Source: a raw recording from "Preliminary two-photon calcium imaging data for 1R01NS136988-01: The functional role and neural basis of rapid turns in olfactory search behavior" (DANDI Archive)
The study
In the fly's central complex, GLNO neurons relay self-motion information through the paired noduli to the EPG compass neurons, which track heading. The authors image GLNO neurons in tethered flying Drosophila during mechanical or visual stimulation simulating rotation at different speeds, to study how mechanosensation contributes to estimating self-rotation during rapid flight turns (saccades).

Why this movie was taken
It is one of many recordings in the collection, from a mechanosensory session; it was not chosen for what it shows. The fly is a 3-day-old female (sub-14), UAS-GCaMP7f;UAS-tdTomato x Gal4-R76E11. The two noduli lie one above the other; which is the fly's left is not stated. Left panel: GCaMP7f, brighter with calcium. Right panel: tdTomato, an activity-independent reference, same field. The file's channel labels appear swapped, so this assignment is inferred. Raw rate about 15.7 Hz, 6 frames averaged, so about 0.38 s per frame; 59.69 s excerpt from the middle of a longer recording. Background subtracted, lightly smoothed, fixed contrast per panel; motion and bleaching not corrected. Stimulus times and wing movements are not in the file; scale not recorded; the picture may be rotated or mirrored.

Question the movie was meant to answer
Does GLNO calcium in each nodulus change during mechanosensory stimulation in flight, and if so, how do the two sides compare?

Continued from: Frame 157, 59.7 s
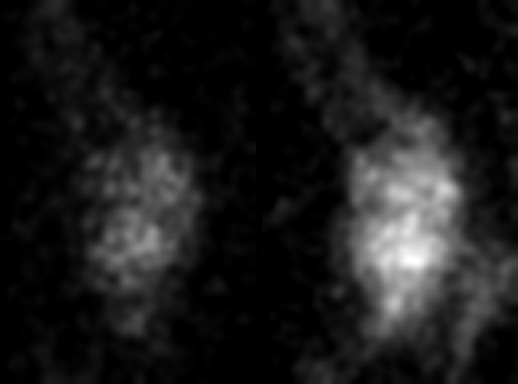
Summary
GLNO neurons carry self-motion signals to the paired noduli, from which, in other work, PEN neurons help shift the EPG heading signal. Here the two sides traded activity throughout. GCaMP7f in the upper nodulus surged at 3.4, 6.9, 8.4, 17.6, 19.1, 21.0 and 47.1 s, among other times, often rising within one or two 0.38 s frames. Bright episodes lasted from under half a second to about 3–4 s (42.5–45.5 and 51.6–55.5 s), and the plateaus imply maintained or renewed firing. The lower nodulus usually neared background during upper surges and recovered between them, taking a clear lead at 1.5–2.3, 11.1–12.2 and 25.6–26.4 s. It is dimmer in absolute terms, but each side varied about three- to fourfold. The coupling was loose: the lower side stayed active beside strong upper calcium at 42.5–43.6 and 48.2–49.0 s, and faded before the upper surge at 38.2–38.6 s. Opposed, partly independent inputs would fit. The last frame returned to weak balance.

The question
This movie answers it partly. Calcium changes in each nodulus, mostly in opposite directions: levels correlate at about −0.6, and frame-to-frame changes are opposed with no lag longer than a frame. The contrast between 0.0 s (upper high, lower near background) and 1.5, 11.9 and 26.0 s (lower clearly ahead) shows this, as do the transitions at 6.5–6.9 and 17.2–17.6 s. The upper is brighter on average, but unequal expression could contribute. tdTomato changes far less; its small shifts have the same spatial pattern as GCaMP7f, so they are best explained by leakage of GCaMP7f into that channel, and movement within the image was small and unrelated to upper calcium. The calcium changes are therefore probably real. Without stimulus times or wing records, none can be assigned to mechanosensory input rather than the fly's own turns, and neither nodulus can be called left or right.

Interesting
1. The two sides mostly behave as opponents. In walking flies PEN activity flip-flops between the noduli with turn direction (PMC5440168), and GLNO neurons provide input to PEN neurons (PMC9477501), so GLNO may supply a matching push-pull signal. The opposition is clear; its link to turns is not tested here. Equal imposed rotations in both directions, with each side scaled to its own range, would test it.

2. The opposition is not strict. Lower calcium can fall while upper calcium is flat (37.9–38.6 s), stay low as the upper declines (36.3–36.7 s), or stay up during strong upper drive (42.5–43.6, 48.2–49.0 s). Partly separate inputs are more likely than direct mutual inhibition alone, with low to moderate confidence given indicator lag. Faster imaging while silencing one side's GLNO neurons would help.

3. Upper drive can last 2–4 s, longer than a typical single saccade. It may reflect held stimuli, merged turns or persistent activity; nodulus columnar neurons are recurrently connected to their GLNO-type inputs in the connectome (PMC9477501), which could help sustain it. The durations are secure, the meaning unknown. Synchronised wing tracking and brief, timed rotation pulses would separate these, with the GCaMP7f leak subtracted before tdTomato is used as a control.

